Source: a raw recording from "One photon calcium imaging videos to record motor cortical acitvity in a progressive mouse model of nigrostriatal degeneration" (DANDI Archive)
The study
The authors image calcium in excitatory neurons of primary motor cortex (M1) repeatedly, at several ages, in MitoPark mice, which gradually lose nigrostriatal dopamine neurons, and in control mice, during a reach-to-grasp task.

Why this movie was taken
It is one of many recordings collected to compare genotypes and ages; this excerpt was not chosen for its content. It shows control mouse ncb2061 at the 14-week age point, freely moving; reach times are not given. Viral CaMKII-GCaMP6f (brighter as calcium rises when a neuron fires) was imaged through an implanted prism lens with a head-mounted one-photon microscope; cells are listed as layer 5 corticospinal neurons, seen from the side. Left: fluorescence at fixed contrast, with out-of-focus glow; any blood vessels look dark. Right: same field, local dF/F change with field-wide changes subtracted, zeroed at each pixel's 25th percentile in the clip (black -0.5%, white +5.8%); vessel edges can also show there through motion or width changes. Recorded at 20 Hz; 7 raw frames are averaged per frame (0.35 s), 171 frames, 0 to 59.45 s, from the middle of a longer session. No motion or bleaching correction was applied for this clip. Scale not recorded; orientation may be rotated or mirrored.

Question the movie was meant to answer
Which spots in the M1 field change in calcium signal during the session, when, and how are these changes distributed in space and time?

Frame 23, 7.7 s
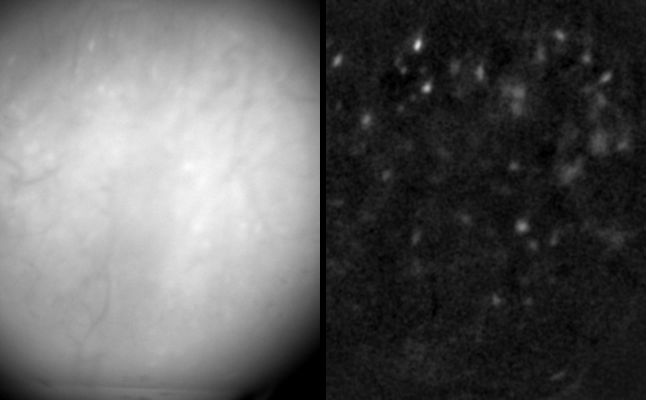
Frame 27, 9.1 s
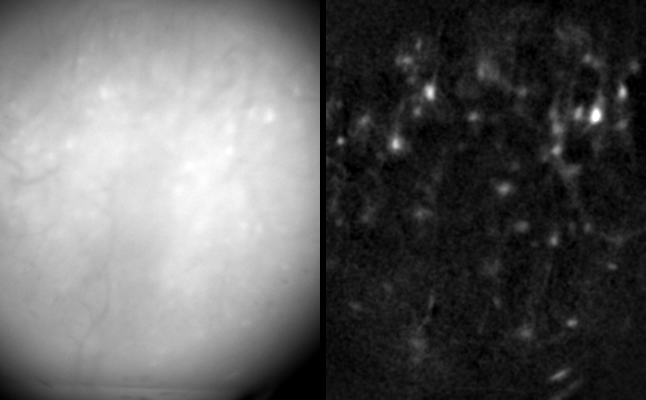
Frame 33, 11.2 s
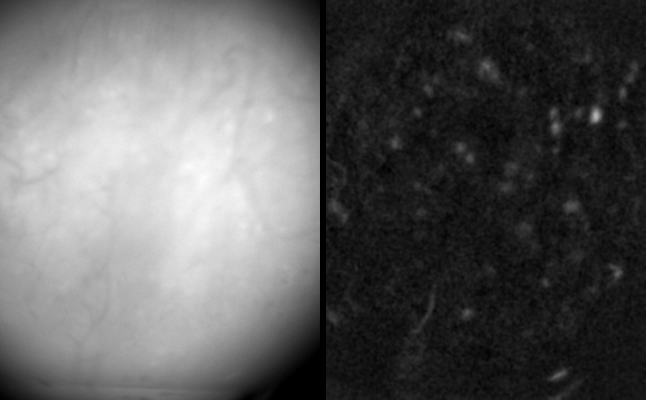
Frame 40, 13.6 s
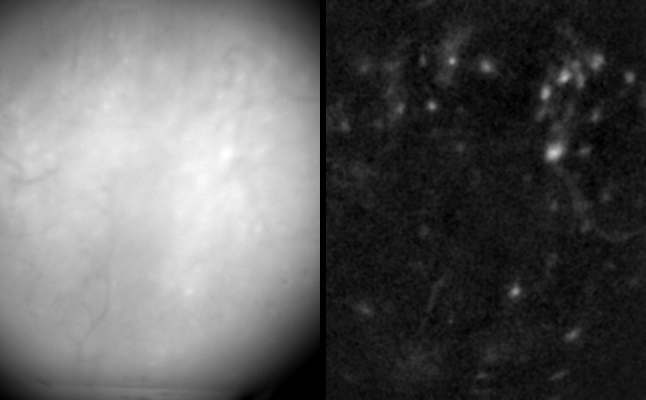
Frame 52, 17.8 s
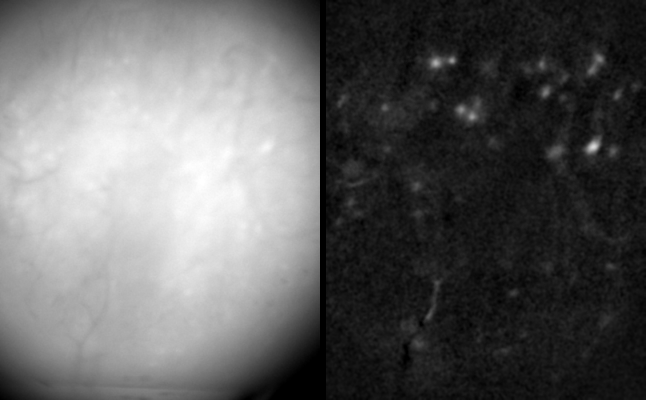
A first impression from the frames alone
The apical process lights up early in an episode and fades while its soma stays bright. Three neurons show the same order. The mid-field cell has a long process at 1.4 s but only a short stub at 3.1 s, when the soma still looks almost as intense, and none at 4.9 s. The top-left soma has a thin process at 35.3 s and none clear at 38.8 s, although it still saturates the display. The cell below the top-left pair has a long process at 42.0-42.3 s, a short one at 44.1 s with a soma about as bright, and none at 45.8 s. Thin dendrites clear calcium faster than somata, and distal calcium entry can depend on firing pattern. Inference: dendritic calcium entry, from bursts or dendritic spikes, may be concentrated at episode onset, with later somatic firing engaging the dendrite less. Faster dendritic clearance alone, or display saturation of the soma, could also give this order. The notes describe the processes but not the repeated dissociation.

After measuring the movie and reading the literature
Dendrites can dim sooner than their cell bodies
In four of five closely checked neurons in one mouse motor cortex movie, the calcium glow of the upward branch faded somewhat sooner than its cell body, which may simply be faster clearance in thin branches, while a special branch response at the start of activity was not established.

The deciding tests (unclipped 20 Hz traces, two-photon imaging, spike recording) could not be run, and the population tests that could be run did not establish the claim of onset-concentrated dendritic calcium.

Neurons of motor cortex, seen from the side, show thin processes toward the putative pia when active. These are real, and motion in the windows is below one pixel. Of the three cells named, one behaves as described. In the mid-field cell the soma is clipped; its nearly unclipped edge peaks at frame 7 with the process and falls to 0.32 by frame 15, when the proximal process is at 0.26 and one distal bin at 0.05. The top-left cell's proximal process is largest at frame 112, when its soma also peaks. The third cell is unclipped: its soma's second peak is 1.15 of the first, its process's second peak 0.63 near the soma and 0.46 further out. Adding two hand-picked cells, the process faded faster than the soma in four of five.

Over six movies, peak-selected processes were lower than somata late in 56 of 75 events (0.36 against 0.47), though not significantly in this movie (11 of 19). The difference vanished with whole-episode selection and reversed with late selection. With processes defined from other times, it was significant in two of six overlapping threshold sets, and the process's gain at somatic re-rises was below its onset gain in one of six. Re-rises selected with the onset gave 0.54-0.72; that selection favours onset.

The likeliest account is faster clearance in thin dendrites, exaggerated by clipping (inferred, about 75%). For the third cell, unequal fixed time constants remove most of the misfit but leave some in certain versions (process chi2 24-42 for 20 points, against 44-73 for equal constants). Layer 5 somata with slower rise and decay than their dendrites are already reported in V1 (PMC6974354), and motor cortex work fits separate dendritic decay (PMC6821494). The source preprint uses cell traces; the passages read contain no dendritic analysis.

Could processing make this? Clipping made most of the mid-field effect. The 25 px background subtraction, the 25th-percentile zero, one-photon overlap and stepping through stills can all hide a faint process or add a neighbour's light. Averaging to 0.35 s limits the time constants but does not create seconds-long differences. None of these alone obviously explains the third cell, although its second rise coincides with a shift of up to 0.8 px and dark bands. One double-peaked cell is what remains of interest.

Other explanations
1. Dendritic entry concentrated at onset (bursts or dendritic spikes), about 10%. For: C's second rise, 1 cell; re-rise gain 0.54-0.72 of onset gain, CIs below 1, in 18-19 events whose process selection included the onset. Against: with held-out processes 5 of 6 overlapping threshold sets include 1 (point estimates 0.83-1.15, 25-167 events) and 1 of 6 is below 1 (0.73-0.76, CI upper 0.96-0.98, 89 events); B's proximal process is strongest late. Not excluded.
2. Display clipping alone: explains most of A; cannot explain C, which is unclipped. About 5% as the sole cause.
3. Refocus or motion: small shifts, but C's second rise coincides with the largest shift (up to 0.8 px) and dark bands in frames 127-130; may lower C's second process value. About 5%.
4. Slow or indicator-saturating soma (including nuclear indicator): same prediction as faster dendrite, not separable here (inference).
5. Overlapping neighbours in one-photon light: shown in the survey gallery and at B; also affects cell (84,87) of the 20-week movie, whose process peaked before its soma edge and so superficially favours onset concentration. About 5%.

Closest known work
Nearest: PMC6974354 (opened by keyword). Layer 5 neurons, awake mouse V1, two-photon GCaMP6s: rise and decay kinetics slower in soma than dendrites; high somato-dendritic coupling; some somatic events attenuate before the tuft, attributed to low-frequency back-propagating spikes. Same: cell class and faster dendritic decay. Differs: area, method, and no onset-versus-re-rise comparison in the passages read.
PMC6821494 (opened by keyword): motor cortex pyramidal dendrites, each segment fitted with its own amplitude and decay from the deconvolved reference, because soma and dendrite decay times differ. Same: fixed-kinetics account. Differs: resolution and aim.
PMC13537764 (opened by keyword): frontal layer 5 ET tufts and somata as separate populations, kinetics estimated separately. Differs: not soma and trunk of one cell.
PMC5504123 (not opened) and PMC13050696 (not opened): leads on firing-pattern-dependent or activity-dependent attenuation of backpropagating spikes.
Left as new: only a possible smaller trunk response at somatic re-rises, seen cleanly in one cell.

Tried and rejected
Unfiltered survey: process outlasted soma, opposite to the finding; the gallery showed neighbouring cells in the line, so rejected.
Peak-selected survey: selection inflates faster fade, so not used as an effect size.
Re-rise gain with onset-including selection: 0.54-0.72; not upheld in 5 of 6 held-out sets.
Downward null direction: 1 and 4 events, too few to compare.
Unconstrained fits: C used a 3 s soma constant contradicted by its own fast drop, replaced by the joint fit; A has the same weakness and was not refitted; B failed (neighbour, dark band).
A registration script failed and one run gave no output.

